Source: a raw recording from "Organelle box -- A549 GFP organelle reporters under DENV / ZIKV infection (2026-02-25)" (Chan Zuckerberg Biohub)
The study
Live A549 human lung adenocarcinoma cells, each well carrying one GFP-tagged organelle marker, were imaged in 3D every 6 h on a spinning-disk confocal in two uninfected wells, a Dengue virus well and a Zika virus well. With this marker there are 9 Dengue, 8 Zika and 17 uninfected fields.

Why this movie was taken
It is one field of many in a survey of organelles under infection, not chosen for what it shows. It comes from Dengue well C3. Left: GFP-tagged NCLN, marking endoplasmic reticulum, as a maximum projection that may not span the whole cell depth. Right: label-free phase, one plane, reconstructed from brightfield. Four frames, at 0, 6, 12 and 18 h after the first; filming began a few hours after virus was added, exact delay and dose not given. 0.352 µm per pixel. Contrast is fixed, gamma 0.7, and the brightest parts can saturate. No channel reports which cells are infected. Bleaching, drift and focus are uncorrected. Cells can move, divide or detach unseen between frames, and fields of one well may overlap.

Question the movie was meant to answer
Do the endoplasmic reticulum marker and the cells' appearance change over 18 h in a well given Dengue virus, and if so how, compared with uninfected and Zika wells?

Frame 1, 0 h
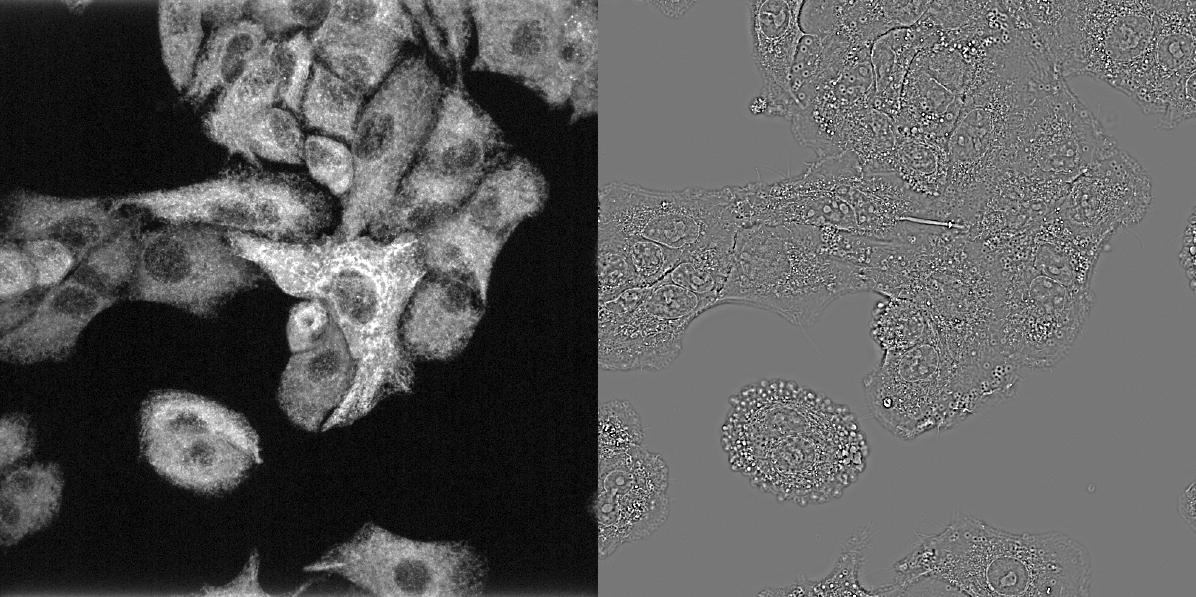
These A549 lung epithelial cells carry GFP on nicalin (NCLN), an ER membrane protein. Other work places NCLN with TMEM147 and NOMO in a complex that joins the Sec61 translocon when ribosomes insert multi-spanning membrane proteins [PMC7505659]. Dengue makes its polyprotein at the ER, needs membrane-insertion factors such as the EMC for its multi-spanning NS4A and NS4B [PMC6521869], and copies its RNA in pockets of remodelled ER membrane; whether it needs NCLN itself is not tested here. The experiment asks whether that takeover visibly changes the ER or the cells' health.

A few hours after virus was added, the ER looks largely conventional. NCLN fills the cytoplasm, leaves nuclei dark, and thins from dense perinuclear membrane to a lacy network at spread edges. One stretched cell in the central cluster has especially strong signal around its nucleus and along its arms, while its neighbours are dimmer; differing expression or cell thickness could explain this, so it does not identify infection. A small, compact cell beside it has a bright ring of ER around a dark hole only about 3 µm across, too small for a nucleus, so probably a vacuole. Most cells are flat and joined in islands. One isolated body with two nuclei, partly divided by a dark seam and so perhaps two cells, is edged with refractile vesicles or blebs. Compact cells in uninfected wells wear the same beaded margin at this time, so it is not by itself a sign of infection or damage.

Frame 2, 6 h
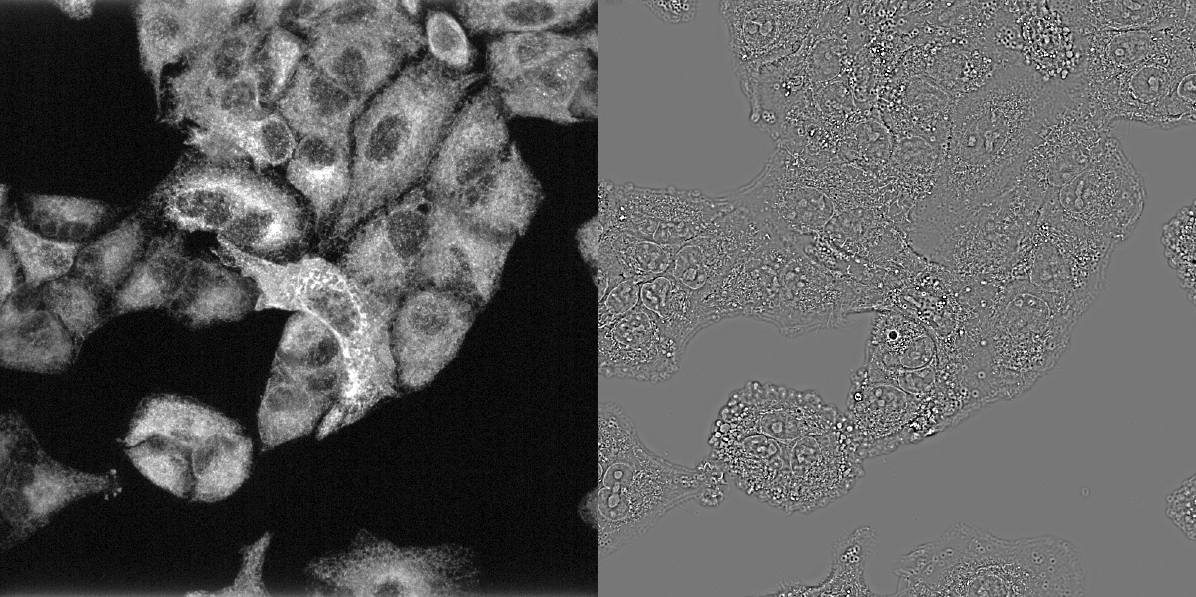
Most of these cells keep a conventional ER and go on crawling, reshaping and holding their contacts, so 6 h has brought no shared ER collapse or widespread death. The brightest cell is one exception. It has pulled in and narrowed its arms, and NCLN-rich membrane around its nucleus now forms coarser, brighter strands with dark gaps. In an upper-island cell, probably the small bright cell that has since spread, a dense NCLN band of about 50 µm² has formed against one side of the nucleus, roughly twice as bright as its surroundings. Dengue is known to gather ER membrane near the nucleus [PMC10754076], but cell shape, thickness or high expression could also explain both.

The long cell above the brightest one, already binucleate, has shortened into a compact cell with dense perinuclear ER, probably by retracting its extension. The small ringed cell's vacuole-like hole is gone; flatter cells with three nuclei now lie where two nuclei lay, so one cell may have divided unseen or another moved in. The isolated body likewise now has three nuclei separated by dark clefts, so it is a cluster, perhaps after an unseen division. A compact, bead-edged cell has appeared at the upper island; it could be stressed or only briefly rounded.

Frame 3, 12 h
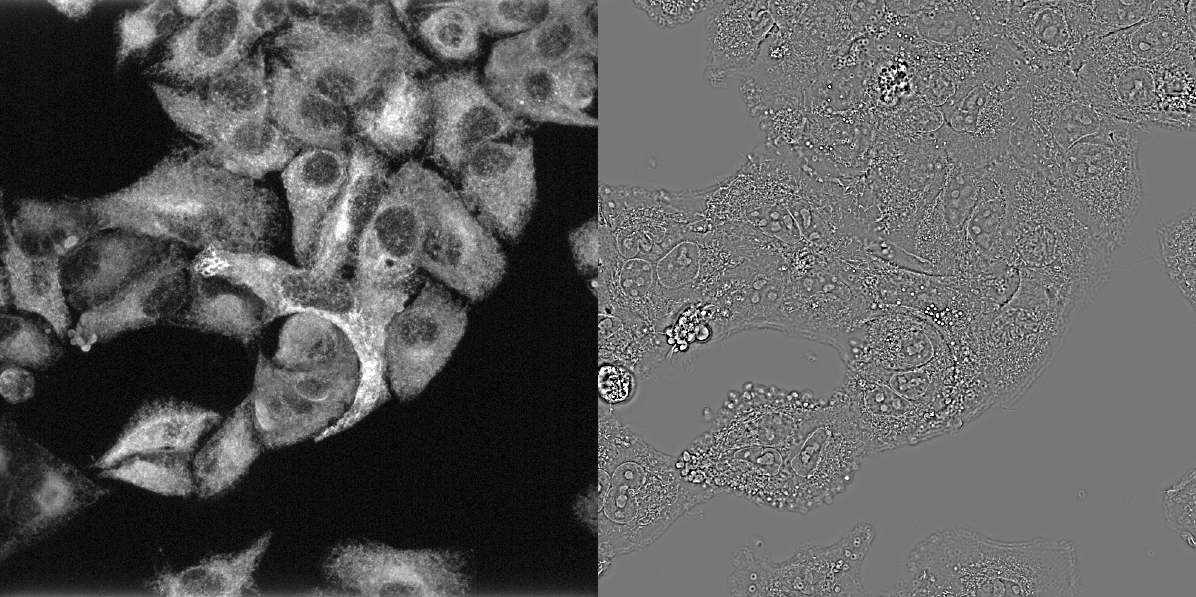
Dense ER now gathers beside the nucleus in a few cells, while most go on migrating and respreading with ordinary ER. In one upper-island cell NCLN fills a patch of about 120 µm² against the nucleus, almost three times brighter than its surroundings, and an elongated cell near the brightest one carries a narrower dense streak. In other work flaviviruses, Dengue included, concentrate ER into perinuclear replication sites, measured at 50-300 µm² for Zika [PMC10754076]; this patch fits that, but without a viral stain thicker cytoplasm is not excluded.

The brightest cell goes the other way: the coarse strands beside its nucleus have faded, and its strongest network lies at the tip of one arm and along the opposite arm. The tip mesh coincides with a granular knot in phase, so it may be redistributed ER or early local damage. The compact binucleate cell above has flattened into a broad cell with finer ER and one dense streak near its nuclei, and the bead-edged cell of the upper island has probably respread as a smooth, intact cell, so compaction of this kind looks reversible. The isolated trio has drawn apart into three elongated cells, one now touching the island.

Stress or death remains local but has increased. A knot of NCLN-positive blebs has appeared at the left island's free edge, with a small round, refractile cell nearby. A refractile clump on the upper island lacks a matching NCLN shape, so it is debris or a dead cell above the imaged planes. Virus, crowding or ordinary turnover could explain these.

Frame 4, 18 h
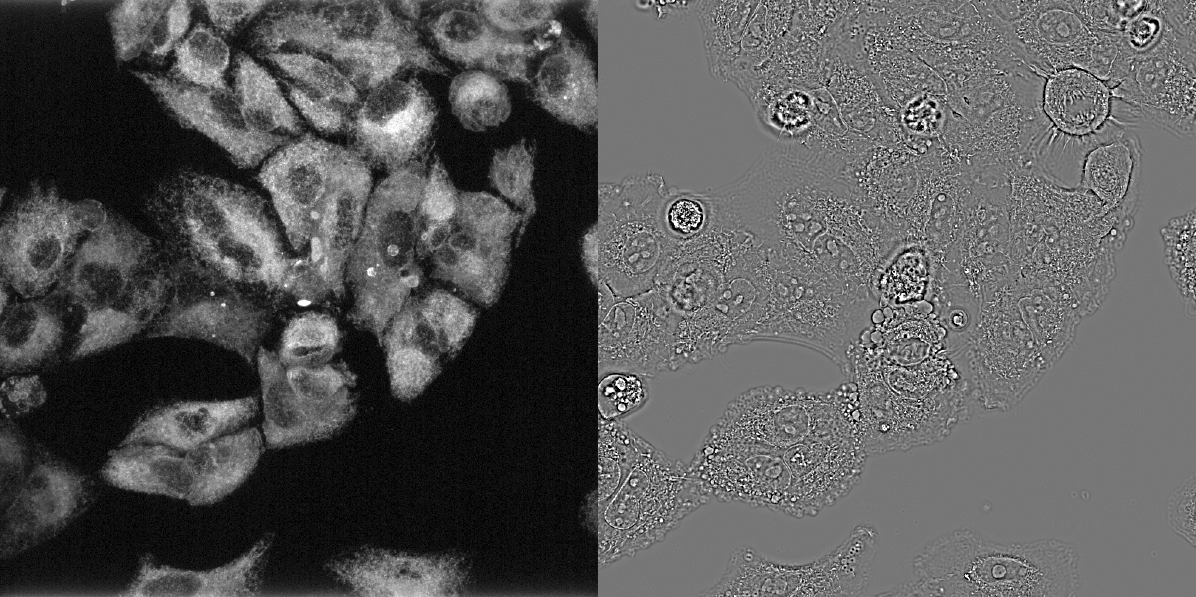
The brightest, stretched cell has been lost, probably by death and fragmentation, although it could have detached unseen. Its NCLN-rich arms are gone. Near its former body lie one intensely NCLN-positive fragment, about 4 by 2 µm, and a refractile clump. The clump itself is not NCLN-bright, so either it has lost its GFP, it sits above the imaged planes, or it came from another cell. Small bright spheres sit on or in neighbouring cells, which may be engulfing remains, but the projection cannot separate uptake from overlying debris. The coarse mesh at its arm tip at 12 h may have been early damage. Dengue could have killed it, but so could marker overexpression or mechanical strain.

The dense perinuclear ER patch of the upper island persists in what is probably the same cell, now about three times brighter than its surroundings and pressed against the nucleus, so this one-sided gathering of ER is lasting rather than a passing shape. It is among the clearest signs here of possible viral remodelling, still without proof.

The upper cell of the group the lost cell embraced has contracted into a compact, NCLN-dense body beside blebs, and more round refractile bodies, mostly without NCLN signal, dot the islands; they are probably dead cells or remains. By contrast, a smooth round cell about 23 µm across, held by retraction fibres at the upper right, is probably entering mitosis, and a gap has opened beside it where a neighbour has narrowed. Most survivors keep a conventional ER, so damage has grown but remains patchy.

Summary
NCLN is an ER membrane protein linked in other work to translocon complexes that help build multi-spanning membrane proteins [PMC7505659]. Dengue makes its polyprotein and replicates its RNA on ER membrane, so infection could remodel this network.

At 0 h most A549 cells had conventional ER, dense around nuclei and lacy at spread edges. By 6 h the cells had crawled and reshaped, the brightest NCLN cell had coarse perinuclear strands, and an upper-island cell had a dense ER band beside its nucleus. By 12 h the brightest cell's strands had faded and its strongest mesh lay along its arms, while compact neighbours had apparently respread. A larger dense patch had formed against the nucleus of an upper-island cell, and a blebbing knot and a round refractile cell marked local damage.

By 18 h the brightest cell was gone, probably dead, leaving a bright fragment and perhaps a refractile clump. The perinuclear patch persisted, a neighbour had compacted and more refractile bodies had appeared, yet most cells stayed spread with ordinary ER.

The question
This movie answers the question partly. Two changes stand out: a few cells gather NCLN into a dense patch on one side of the nucleus from 6 h on, lasting from 12 to 18 h in what is probably one cell; and large refractile bodies (over 60 µm²) rise from none at 0 h to seven at 18 h. No shared ER collapse appears across the islands.

Other fields put this in context. In two more fields of the Dengue well, large refractile bodies rose from two to four and from two to seven, and one of these fields developed striking perinuclear ER patches in many cells. In two uninfected fields they went from two to none and from three to two, and off-centre ER was mostly softer, though not absent. A Zika field changed most: many cells gathered ER beside the nucleus, and some thinned to a coarse peripheral mesh, while its refractile count hardly changed (five to six) though their area rose. The Dengue well therefore resembles a milder, patchier form of the Zika pattern. This is suggestive, not proof: only six fields were compared, there is one well per virus, infected cells are not identified, and patch area overlaps between Dengue and uninfected fields. Beaded cell margins occur in uninfected wells too. Overall NCLN brightness fell in this field, but bleaching and focus are uncorrected.

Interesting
1. The brightest NCLN cell was the one lost. High marker expression may strain the ER or sensitise cells to virus. An uninfected field also holds a very bright compact NCLN cell that becomes a refractile body with an intense core, so virus is not required. Confidence is low. Test: track survival against starting NCLN signal in all infected and uninfected fields, with viral antigen staining at the end.

2. A few cells carry a dense NCLN patch on one side of the nucleus at 6, 12 and 18 h. The clearest is about three times brighter than its surroundings and spans roughly 80-120 µm², within the 50-300 µm² reported for perinuclear ER clusters where Zika replicates; Dengue is reported to use similar sites [PMC10754076]. Thicker cytoplasm remains possible. Confidence is moderate that ER is gathered there, low that virus causes it. Test: co-stain NS3 or double-stranded RNA, and correct for thickness using the full 3D stack.

3. The cells embraced by the brightest cell, with three nuclei from 6 h, show nested, rounded outlines at 12 and 18 h, with NCLN-positive spheres in or on nearby cells at 18 h. Cell-in-cell invasion or uptake of remains is possible, but overlap could look the same. Confidence is low. Test: minute-scale 3D imaging with plasma-membrane and lysosome markers, plus a caspase reporter.

